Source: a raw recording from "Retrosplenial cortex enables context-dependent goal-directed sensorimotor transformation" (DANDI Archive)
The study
Thirsty head-fixed mice learn to lick for water within 1 s of a brief whisker deflection, but only during one of two background noises, which alternate every 20 trials; licking after a tone is always rewarded. The authors ask how context changes cortical activity flow from sensation to movement.

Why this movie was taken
One of many widefield sessions, not chosen for content. Awake male mouse PB173 (C57BL/6), left dorsal cortex through cleared skull; jRGECO1a (line inferred), brighter means more population calcium; single cells unresolved. One dF/F panel, black -3.6% to white +8.6%, relative to each pixel's 25th percentile in the clip. Anterior right, lateral up, midline at bottom; top right corner is outside the brain. 200 frames, 0-29.85 s, each averaging 15 raw frames (0.15 s), lightly smoothed, enlarged 2x; pixels 27.8 µm. No haemodynamic, motion or bleaching correction, so blood and movement also alter brightness. Pink noise (whisker unrewarded): 2.9 s whisker deflection, first lick ~3.2 s, no water; 11.9 and 19.7 s no-stimulus trials, no lick response. Other movements unlisted. Approximate atlas positions (x from left, y from top, %): whisker S1 (36,42), S2 (34,26), auditory (26,18), tongue/jaw S1 (61,41), M1 (74,52), anterolateral motor (80,66), whisker M1/M2 (70,81), retrosplenial (43,90).

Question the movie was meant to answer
Does cortical fluorescence change around the whisker deflection, licking and no-stimulus trials, and if so where and when?

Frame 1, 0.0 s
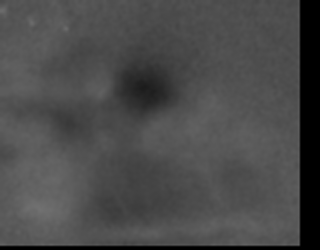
This is the left dorsal cortex of an awake mouse, where jRGECO1a brightens as calcium enters spiking neurons, so each pixel pools many cells and their processes. In mice, a whisker deflection is relayed through brainstem and thalamus to whisker S1, then S2 and whisker motor cortex. Anterolateral motor cortex helps plan licking, and tongue/jaw areas take part in its execution and feedback. The same touch earns water in one background noise but not the other, so context must alter how readily sensory activity reaches the licking circuit. Here pink noise signals no reward, and the deflection is due at 2.9 s.

For now the cortex is in a fairly quiet, spontaneous state, with most areas close to their own low reference level and no strong activation of whisker S1, S2 or frontal cortex. It is not uniform: posteromedial cortex, probably visual areas, is slightly raised, while a compact patch between whisker S1 and tongue/jaw S1, probably snout or lip representation, sits clearly below its reference. Neurons there may be briefly less active than usual, perhaps after earlier facial movement, but increased local blood absorbing the light could produce the same dip. One frame cannot separate these.

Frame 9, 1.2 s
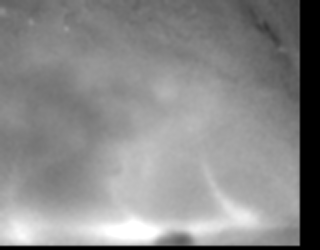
Cortical activity rises well before the 2.9 s deflection, so this is spontaneous or self-generated rather than a response to the task touch. From about 0.5 s separate populations brighten together: near whisker S1/S2, just medial to tongue/jaw S1, and in posterior, probably visual, cortex. By 0.8 s the signal has spread through the lateral sensory areas, including the earlier dipped patch, which recovered within half a second. That is fast for blood volume, so reduced firing now seems the likelier cause of the dip. The animal has probably begun to whisk, move its face or become aroused, though no behaviour is shown.

By 1.2 s medial and frontal cortex has brightened sharply while the lateral patches lose contrast. In other mouse recordings, movement recruits much of dorsal cortex, so part of this may be neural. However, the abrupt brightening along the midline and a thin vessel-like line suggests the brain shifted, and much of the medial rise cannot be read as calcium.

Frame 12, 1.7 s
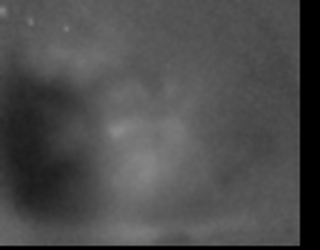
Activity now moves between areas and ends in a sharp fall in visual cortex, still 1.2 s before the deflection. At 1.4 s the probable snout or lip patch beside tongue/jaw S1, below its reference at the start, becomes the strongest focus. It fades by 1.5 s as signal extends into neighbouring face cortex and a small focus appears medial to whisker S1. By 1.7 s frontal cortex is near reference while medial somatosensory cortex, probably trunk and hindlimb, stays raised. This order suggests self-generated facial and then body movement, though behaviour is not shown.

Posteromedial, probably visual, cortex drops well below its reference, mostly within 0.15 s. The speed and region-shaped border suggest that many neurons stopped firing together, perhaps a local down state, with calcium then being cleared. Blood could deepen the dip but rarely changes so abruptly. The midline and vessel brightening is still strong at 1.4 s and mostly gone by 1.5 s, as the flickering lateral brain edge also calms, which supports brain movement as part of its cause.

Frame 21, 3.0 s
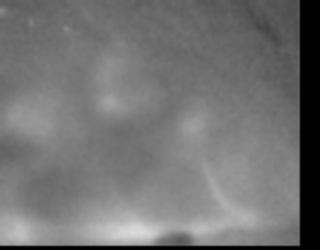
Whisker S1 now shows a compact focus, about half a millimetre across, with activity reaching laterally into S2, about 0.1 s after the deflection, as expected if touch has reached cortex through thalamus. It replaces a broader patch, about 1 mm across, that was active from about 2.5 s, perhaps from whisking. Its site and size match this mouse's whisker S1 response to a deflection in another session, so a touch response is likely, on top of ongoing activity. A second focus just medial to tongue/jaw S1 was already forming at 2.9 s and precedes the first lick at about 3.2 s, so it may reflect mouth or forelimb movement or lick preparation.

Beforehand, quiet patches came and went. Visual cortex largely recovered by 1.8 s, and by 2.3 s an arc from lateral visual cortex through the snout or lip patch into M1 had fallen about 2% below reference. The lateral visual patch stayed low until 2.7 s and is now above reference. These rapid reversals favour local pauses in firing. However, midline and vessel brightening returned from 1.8 s and persists, so displacement or blood changes may inflate the wider rise.

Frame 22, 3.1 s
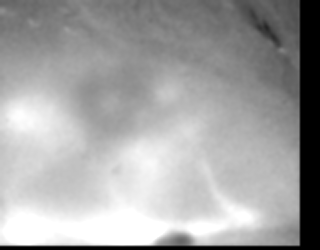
The cortex switches within 0.15 s from a local touch-related pattern to near-global activation, as the mouse is about to make, or is just making, its first lick (about 3.2 s). Lateral visual cortex, medial somatosensory cortex (probably trunk and limb) and the probable snout or lip patch brighten together, without a visible wave spreading from whisker S1. This suggests a shared drive, such as arousal and whole-body movement accompanying the lick, rather than step-by-step spread of the touch signal.

Whisker S1 and S2 barely rise, and their cells now form a relatively dim island. The touch response was probably brief, perhaps curtailed by local inhibition, though the wider rise may hide what remains. The focus medial to tongue/jaw S1 persists but blends into its surroundings, and anterolateral motor cortex rises only diffusely, so no distinct licking circuit stands out.

The midline saturates while the frontal vessel and lateral brain edge sharpen, so the brain has probably moved, inflating the medial rise especially.

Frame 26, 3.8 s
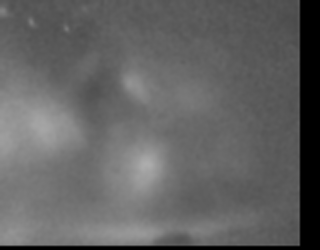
The shared activation around the first lick (about 3.2 s) resolves into a strong limb or trunk response and then collapses. At 3.3 s medial somatosensory cortex, probably hindlimb and trunk, becomes the dominant focus and saturates the scale, while the probable snout or lip patch also peaks. Peaking just after the lick, both probably carry feedback from posture and face movements, although motor drive could contribute.

Most of the fall comes between 3.5 and 3.6 s, when the midline and frontal vessel also fade. jRGECO1a usually clears more slowly, so the brain settling back into place probably adds to falling activity. The limb focus shrinks but outlasts the vessel signal, supporting a real calcium response.

By 3.8 s visual and limb cortex remain raised, whereas anterolateral motor cortex is near reference and tongue/jaw S1 only faintly raised. This gives no sign of vigorous licking continuing after no water arrived. A new compact focus just anterior to whisker S1 probably reflects renewed small-whisker or lip input.

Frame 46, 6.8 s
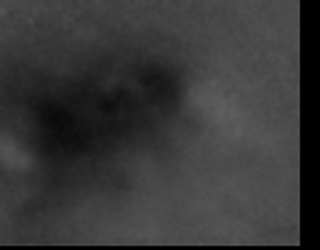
The cortex leaves its movement-linked active state and settles into fast, regional swings between activity and silence. A weaker widespread rise at 4.2 s comes with renewed midline and vessel brightening, probably another body movement. These signs fade by 4.8 s and are nearly gone by 6.3 s, so the later patterns owe less to displacement or blood.

Populations then take turns, often reversing within 0.15 s. Posterior retrosplenial and visual cortex falls at 5.3 s, and retrosplenial cortex peaks at about 5.6 s while whisker S1 and the snout or lip patch are quiet. Visual cortex becomes the strongest population at 6.0 to 6.2 s. Retrosplenial cortex is low again at 6.3 s, as posterior visual foci and the snout or lip patch are active. By 6.8 s neurons from visual cortex through whisker S1 to that patch have gone quiet together, while frontal cortex stays near reference.

Such alternation resembles the synchronised up and down states known from quiet wakefulness, suggesting waning arousal. The quickest swings approach the fastest rhythm this sampling can follow, so the true rhythm may be faster; in awake mice, visual and retrosplenial cortex can share brief 5 Hz oscillations (PMC12894671). Reversals this quick favour changes in firing over blood.

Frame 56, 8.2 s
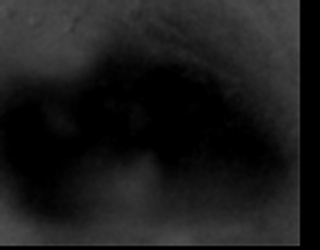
Cortical populations first take turns, then much of the dorsal cortex falls quiet together, which strengthens the reading of synchronised up and down states in a mouse of low arousal. The broad silence at 6.8 s lifts by 7.0 s as whisker S1 and the probable snout or lip patch recover. At 7.5 s these face populations are strongly active while neighbouring medial somatosensory cortex, probably hindlimb and trunk, is suppressed. Posteromedial visual cortex, raised at 7.4 s, collapses towards the display floor by 7.7 s while face cortex is still active. Only 0.15 s later they have swapped: the snout patch has dropped, visual and retrosplenial cortex are raised, and a small focus, possibly forelimb, is active between the two.

Then, within about 0.3 s, signal from visual cortex through whisker S1 and tongue/jaw S1 to M1 falls to the display floor, most of it in the last 0.15 s. The hindlimb area, lately quiet, and posterior lateral cortex, probably auditory, are less affected. Such abrupt loss probably reflects a shared pause in firing, perhaps from withdrawn recurrent and thalamic drive. Lateral vessel texture sharpens, so slight movement, or blood, may deepen it, but neither readily explains the regional pattern.

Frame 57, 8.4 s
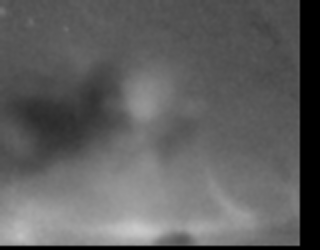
The shared silence breaks almost everywhere within about 0.15 s, with no task stimulus, so the cortex probably receives an internal drive such as brief arousal or the start of a movement. Frontal, tongue/jaw and lateral areas return to about their reference or slightly above it, and the probable snout or lip patch overshoots to become a compact focus, suggesting facial movement or its feedback. So fast a recovery supports paused firing over blood volume as the main cause of the dip, since blood changes more slowly.

Release is uneven. Visual cortex and a tongue of tissue reaching into posterior whisker S1 stay below reference, so neurons there probably resume firing later, and a spot medial to tongue/jaw S1, possibly forelimb, lags its neighbours.

Medial cortex, including retrosplenial and probable hindlimb/trunk areas, rises strongly, but the midline and frontal vessel brighten again. Midline and frontal signals also rise without calcium in tdTomato mice doing a similar task (PMC8285666), so blood or movement may inflate the medial rise, although the outer brain edge gives little sign of a shift.

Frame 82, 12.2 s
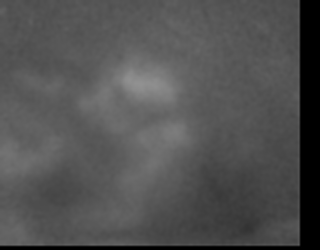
The cortex returns to regional turn-taking after the broad release at 8.4 s. Probable hindlimb/trunk cortex peaks at 8.6 s, and by 9.0 s the medial rise has gone along with the midline and vessel brightening. Visual cortex then swings from below reference at 9.6 s, beside a compact focus on its border with whisker S1, to its strongest activity at 10.2 s. At 10.7 s whisker S1, the snout or lip patch and adjoining motor cortex dip together while visual cortex stays raised; by 11.1 s the snout patch has rebounded. Without a task stimulus, these probably reflect local up and down states. The midline and frontal vessel are dark from about 10.5 s, perhaps from delayed vessel dilation, so blood may deepen nearby dips.

At 12.2 s, 0.3 s into a no-stimulus trial, the snout or lip patch and a focus medial to tongue/jaw S1, perhaps forelimb, are active, whereas anterolateral motor cortex is near reference. Both foci were already faintly active from 11.7 s, before the trial began, so spontaneous face or forelimb movement is the likelier cause. Because no lick response follows, activity medial to tongue/jaw S1 is not specific to lick preparation.

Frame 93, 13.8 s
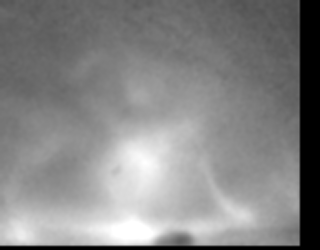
The cortex moves from small, alternating local activations to a dominant, probably hindlimb and trunk response, suggesting that the mouse has made a larger body movement. At 12.3 s the probable hindlimb population brightens, joined by the probable forelimb population at 12.4 s, and both weaken by about 13.0 s. Visual cortex near whisker S1 is prominent at 13.2 s, and the snout or lip patch at 13.4 to 13.5 s. Within the next 0.3 s, medial somatosensory cortex surges from little above reference to about 8%, centred where the hindlimb focus appeared earlier, while whisker S1 and anterolateral motor cortex rise only diffusely.

The midline and frontal vessel brighten sharply, but the outer brain edge stays steady, so blood or other non-calcium light changes may add to the medial signal as readily as displacement. The compact limb focus, away from these structures, is more likely neural, carrying motor drive, sensory feedback, or both.

This comes 1.9 s into a trial with no stimulus and no lick response, so the similar limb surge at 3.3 s need not be specific to touch or licking.

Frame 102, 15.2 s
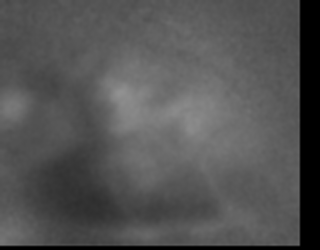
The probable body movement continues in at least two bouts and then ends. Hindlimb/trunk cortex dims by 14.1 s and brightens again at 14.3 s in step with the midline and frontal vessel, while a posterior lateral focus, probably auditory or S2, appears briefly. From 14.4 to 14.7 s the midline and vessel signals fade quickly, whereas the limb focus shrinks in place and lingers faintly at 15.0 s. Its gradual decline fits jRGECO1a clearing after firing subsides, and supports real limb activity.

Activity then shifts to visual cortex, which stands out with a sharp, rounded border by 15.0 s, as a shared burst in one area would. Within about 0.2 s it collapses to a small lateral remnant, and posteromedial and retrosplenial cortex falls below reference. Whisker S1 near the snout patch and probable forelimb cortex rise instead. This probably marks a return to regional up and down states as arousal wanes, though delayed blood inflow may deepen the medial dip.

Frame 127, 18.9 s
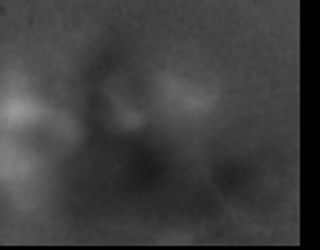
The cortex passes through another probable body movement, then returns to local up and down states without a task stimulus. At 15.8 s whisker S1 forms a rounded active patch about 1 mm across, probably from self-generated whisking or spontaneous synchrony. It resembles the patch seen before the deflection more than the compact focus at 3.0 s. By 16.2 to 16.4 s hindlimb/trunk cortex surges as the midline and frontal vessel brighten again.

The limb response has largely faded by 16.7 s, along with the midline and vessel signal. At 17.7 s whisker S1, the snout or lip patch and probable forelimb cortex are active together, suggesting facial and forelimb movement, while visual cortex is depressed, reaching its lowest at 18.0 s with retrosplenial cortex. Visual cortex recovers by 18.3 s, and at 18.8 s it and the face patch near tongue/jaw S1 burst together, each above 4%. Within 0.15 s this shared burst breaks up: visual activity is smaller and more posterior by 18.9 s, and medial somatosensory, retrosplenial and whisker motor cortex are low, while tongue/jaw S1 is modestly raised. Such abrupt, opposing swings favour regional changes in firing, although delayed blood inflow after the limb activity could deepen the medial dip.

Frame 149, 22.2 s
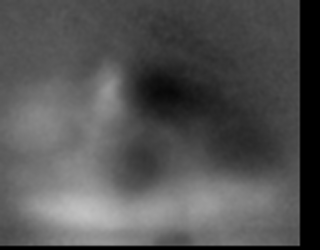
The cortex shows probable body-movement surges just before and just after the 19.7 s no-stimulus trial begins, then splits into two opposed networks. At 19.4 s retrosplenial, probable hindlimb/trunk and whisker motor cortex surge as the midline and vessel brighten, and all fade by 19.7 s. At 20.0 s only modest foci near visual cortex and whisker S1 stand out, but at 20.3 s probable hindlimb/trunk and forelimb cortex reach about 5%. The snout or lip patch peaks at 20.6 s. With no stimulus and no lick response, this limb activity is probably self-generated; anterolateral motor cortex rises only diffusely. By 21.1 s lateral visual cortex, whisker S1 and tongue/jaw S1 are active together, perhaps with facial movement.

Much of the cortex then falls below reference by 21.6 s, sparing a focus near the snout patch, and at 22.1 s a deeper low covers visual, retrosplenial, hindlimb and face cortex. Only 0.15 s later, a band from retrosplenial to whisker motor cortex is strongly active, with visual cortex and whisker S1 raised, while face cortex through M1 stays suppressed. The probable hindlimb area is still low and the frontal vessel is not bright, unlike the movement bouts, so shared firing seems likelier than movement or blood.

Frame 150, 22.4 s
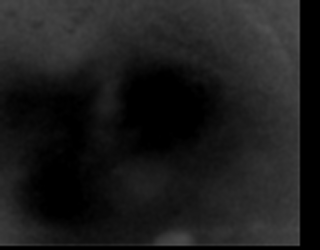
The opposed networks at 22.2 s give way to a nearly cortex-wide low, as at 8.2 s, probably a shared down state in which recurrent and thalamic drive briefly fail. It is the second low in 0.3 s, so the cortex seems to be in a fast synchronised rhythm, and this sampling may miss cycles. Within about 0.15 s, retrosplenial and visual cortex drop from raised to near the display floor, and the face-cortex silence deepens and spreads medially. Whisker S1 keeps only a faint remnant. The probable hindlimb area, the low island before, is now slightly less depressed than its surroundings, while frontal and posterior lateral cortex are only mildly below reference. That regional pattern favours paused firing.

The posterior medial collapse, about nine percentage points, is fast for jRGECO1a, which in mouse visual cortex takes about 0.4 s to fall by half after a stimulus (PMC4846379). Blood or movement could therefore exaggerate it. Yet the frontal vessel does not stand out from its surroundings, and a calcium-insensitive mouse in this study shows no regional change of that size in 0.15 s, so a large neural part is likely.

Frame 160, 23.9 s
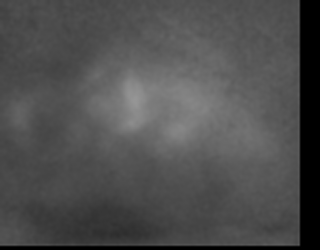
The cortex-wide silence breaks unevenly, and medial and lateral networks then swap roles. By 22.6 s, retrosplenial and medial somatosensory cortex rise above reference while visual cortex and the probable snout or lip patch stay low. By 22.8 s visual cortex has recovered, but the face-cortex silence deepens again and extends anteriorly into M1. This low largely lifts by 23.1 s, whereas visual cortex falls again from 23.0 s and stays mostly quiet. The snout patch then becomes the strongest focus at 23.6 s, with M1 faintly raised.

By 23.9 s, activity spans whisker S1, the snout patch, probable forelimb cortex, tongue/jaw S1 and M1, whereas retrosplenial cortex dips slightly. The face and motor populations that fell silent together thus recover together, probably through shared thalamic and recurrent drive. Facial movement could add to this, but behaviour is not shown.

The frontal vessel stays inconspicuous throughout, so these swings owe little to the movement or blood changes that accompany the limb surges. The medial band returns here as it appeared at 22.2 s, which supports neural activity as its main source both times.

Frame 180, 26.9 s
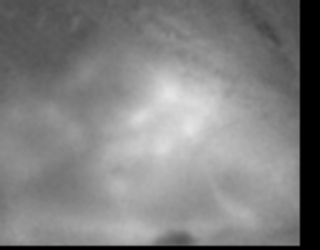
The cortex moves through two probable movement bouts, the second recruiting a broad face and limb network. Visual and tongue/jaw cortex lead at 24.3 s, then probable hindlimb/trunk cortex becomes a focus at 24.8 to 24.9 s as the midline and frontal vessel brighten. By 25.4 s these signs and the limb focus have largely gone, while the snout or lip patch peaks and visual cortex stays active.

From 26.4 s activity builds in whisker S1, tongue/jaw S1 and a focus just medial to it, probably forelimb, before the midline and vessel signal returns at 26.9 s. Tongue/jaw S1 and probable forelimb cortex then reach nearly 7%, with foci across the snout patch and neighbouring limb cortex, while anterolateral motor cortex rises diffusely and visual cortex only modestly. The lead favours neural drive or early movement feedback, although the lateral brain edge also sharpens, so real displacement may inflate the peak. Hindlimb cortex rises about as much as in the first bout but no longer dominates, suggesting a different mix of body parts, perhaps grooming or licking. No listed task event explains it.

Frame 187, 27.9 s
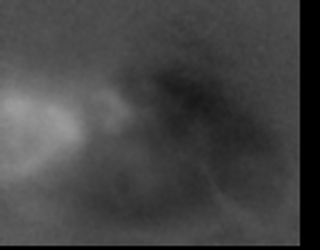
The broad face and limb network switches off in stages, and visual cortex takes over as the main active population. Between 27.0 and 27.3 s the general activation falls as the midline and vessel signs fade, so the brain settling back probably steepens the drop. The mouth-side face patch and probable hindlimb/trunk cortex outlast the rest at 27.2 s, perhaps as the last movement or its feedback.

Silence then begins in tongue/jaw S1, just below reference at 27.6 s, and by 27.8 s takes in the adjoining mouth-side patch, while a small, probably forelimb focus medial to tongue/jaw S1 fades. By 27.9 s the low spans tongue/jaw S1, M1 and medial somatosensory cortex, sparing a whisker S1 focus and sharply bordered visual cortex. Tongue/jaw S1 was among the strongest areas at 26.9 s, so fatigue or inhibition after strong firing may start this pause, and loss of recurrent drive could spread it. Delayed blood inflow is plausible in this recently active cortex, but the sudden extension within 0.15 s favours reduced firing.

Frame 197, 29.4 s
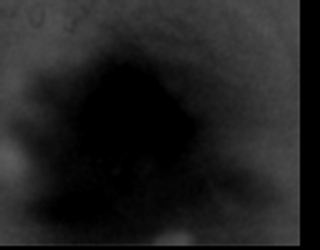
The cortex repeats its earlier sequence: posterior and face networks oppose each other and flip rapidly, then most populations fall silent together, without a listed task event. Visual activity fades by 28.2 s, as whisker S1 cells bordering the snout or lip patch form a focus that rounds up by 28.4 s. Visual cortex bursts at 28.5 s, then by 28.8 s visual and retrosplenial cortex plunge to the display floor as face cortex falls too. Within 0.15 s these posterior areas rebound above reference and strengthen until 29.1 s, while face cortex stays at the floor.

By 29.4 s the silence has engulfed whisker S1, hindlimb/trunk, retrosplenial and most visual cortex, sparing a far posterior remnant; frontal and lateral areas dip only mildly. As around 22.2 s, lows recur with a brief posterior recovery between them, which favours a synchronised rhythm of down states, probably from repeatedly failing recurrent and thalamic drive. The last collapse exceeds six percentage points in 0.15 s, faster than jRGECO1a usually clears, so blood or movement may exaggerate it. The midline and frontal vessel do not brighten, however, so it lacks the optical signs of the movement bouts.

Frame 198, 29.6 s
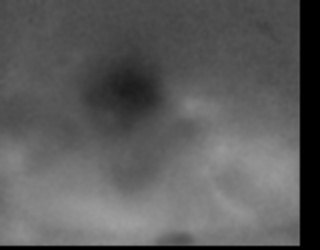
The shared silence ends within about 0.15 s, and no task event is listed, so an internal drive such as brief arousal or movement onset probably restarts firing. As at 8.4 and 22.6 s, release is uneven. Retrosplenial, whisker motor and other frontal cortex go from below reference to clearly above it, and a small tongue/jaw S1 focus appears, while lateral areas only return to about reference. Probable hindlimb/trunk cortex recovers but remains a dimmer island, unlike the limb-dominated movement bouts.

Whisker S1 neurons bordering the snout patch stay well below reference. Their population was a focus at 28.4 s, and face cortex stayed at its floor from 28.9 s, so local fatigue or inhibition may delay their return; delayed blood inflow could also deepen this remnant.

The midline and frontal vessel brighten, so movement or blood may inflate the medial rebound, whereas the whisker S1 lag, far from those structures, is more likely neural.

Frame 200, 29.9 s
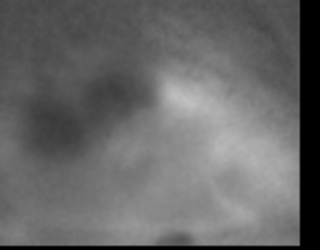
Activity recovers across mouth and frontal cortex while the silence moves into visual cortex, so the shared down state ends at different times in different populations. The small tongue/jaw S1 focus strengthens and extends toward the snout or lip patch, as M1 brightens and probable hindlimb/trunk cortex nearly rejoins its surroundings. Mouth or face movement could drive this, but no lick is listed. By 29.7 s lateral visual cortex drops below reference, then partly recovers by 29.9 s. The whisker S1 low shrinks and becomes shallower, ending sharply against the active mouth area, which suggests separate local circuits.

The signal around the frontal vessel peaks at 29.7 s and then eases while the mouth focus keeps rising, favouring neural recruitment there.

Across the clip, signal rises around the deflection and lick, strongest in probable hindlimb/trunk cortex. Similar surges occur without a stimulus or listed lick, including one about 0.6 s into the second no-stimulus trial, so this single trial cannot isolate lick-planning activity. Only the compact whisker S1 focus at 3.0 s carries a touch-like signature. The no-stimulus trials show no distinct anterolateral motor response, only diffuse rises shared with neighbouring cortex.

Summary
Whisker touch reaches cortex through brainstem and thalamus, then S1, S2 and motor areas, while movement, arousal and recurrent activity continually reshape the same populations. In this movie, these internal influences dominate. Facial and visual areas brighten spontaneously by 1.2 s, and visual cortex drops abruptly at 1.7 s. A compact whisker S1 focus with S2 activity appears at 3.0 s, just after the deflection. Nearly all cortex brightens by 3.1 s, around the first lick, and probable hindlimb/trunk cortex peaks at 3.3 s and persists at 3.8 s. Similar limb surges recur without a stimulus or listed lick, at 13.8, 16.4, 19.4, 20.3 and 24.8 s; a broader face and limb network, strongest in tongue/jaw S1 and probable forelimb cortex, follows at 26.9 s. Between these probable movement bouts, regions alternate between active and quiet, often reversing within 0.15 s, with near-global lows at 8.2, 22.4 and 29.4 s that release rapidly but unevenly. At 29.9 s mouth and frontal cortex is active beside quiet whisker S1 and visual patches. Brain movement probably inflates medial signal at 1.2, 3.1 and 26.9 s, when the lateral brain edge also flickers; blood or movement may contribute whenever the midline and vessel brighten.

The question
Partly. Fluorescence rises around the deflection and lick: whisker S1/S2 at 3.0 s, nearly everywhere at 3.1 s, and mainly probable hindlimb/trunk cortex at 3.3 s, fading by 3.8 s. Whisker S1 was already active by 2.5 s, but as a broad patch about 1 mm across; the 3.0 s focus is about 0.5 mm across and matches this mouse's whisker response in another session, so it is probably touch-evoked. From 3.1 s, movement, licking and artefact cannot be separated. Anterolateral motor cortex rises only diffusely. In the no-stimulus trials, snout and probable forelimb foci at 12.2 s had begun before the trial, and limb surges appear at 13.8 and 20.3 s without a lick response; none shows distinct frontal activation. With one deflection in one context, this movie cannot show how context acts.

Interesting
1. Near-global lows at 8.2, 22.4 and 29.4 s end within about 0.15 s in most areas. They could be awake down states, meaning shared pauses in firing at low arousal. Lows only 0.3 to 0.6 s earlier (visual cortex at 7.7 s, wider at 22.1 and 28.8 s) suggest a fast rhythm that this sampling may not resolve. Large epileptiform events, known in some calcium-indicator mouse lines (PMC5604087), are an alternative. I am moderately confident of a neural cause, less so of its type. Multi-site electrode recordings with pupil video, faster sampling and haemodynamic correction would test this.

2. Between paired lows, face cortex stays quiet while retrosplenial and visual cortex briefly recovers (7.8, 22.2 and 28.9 to 29.1 s). The two networks might run at different phases or recover at different speeds. My confidence is low to moderate, with three cases. Many sessions could show whether this order exceeds chance; silencing face cortex optogenetically would test causation.

3. Probable hindlimb/trunk cortex dominates the surge at 13.8 s and is a focus at 24.8 s, but tongue/jaw and forelimb populations dominate at 26.9 s. Different movements may recruit different body maps. I am moderately confident of limb activity, less so of the behaviour. Body video, motion registration and a calcium-independent reference channel would separate movement-related firing from blood and brain shift.

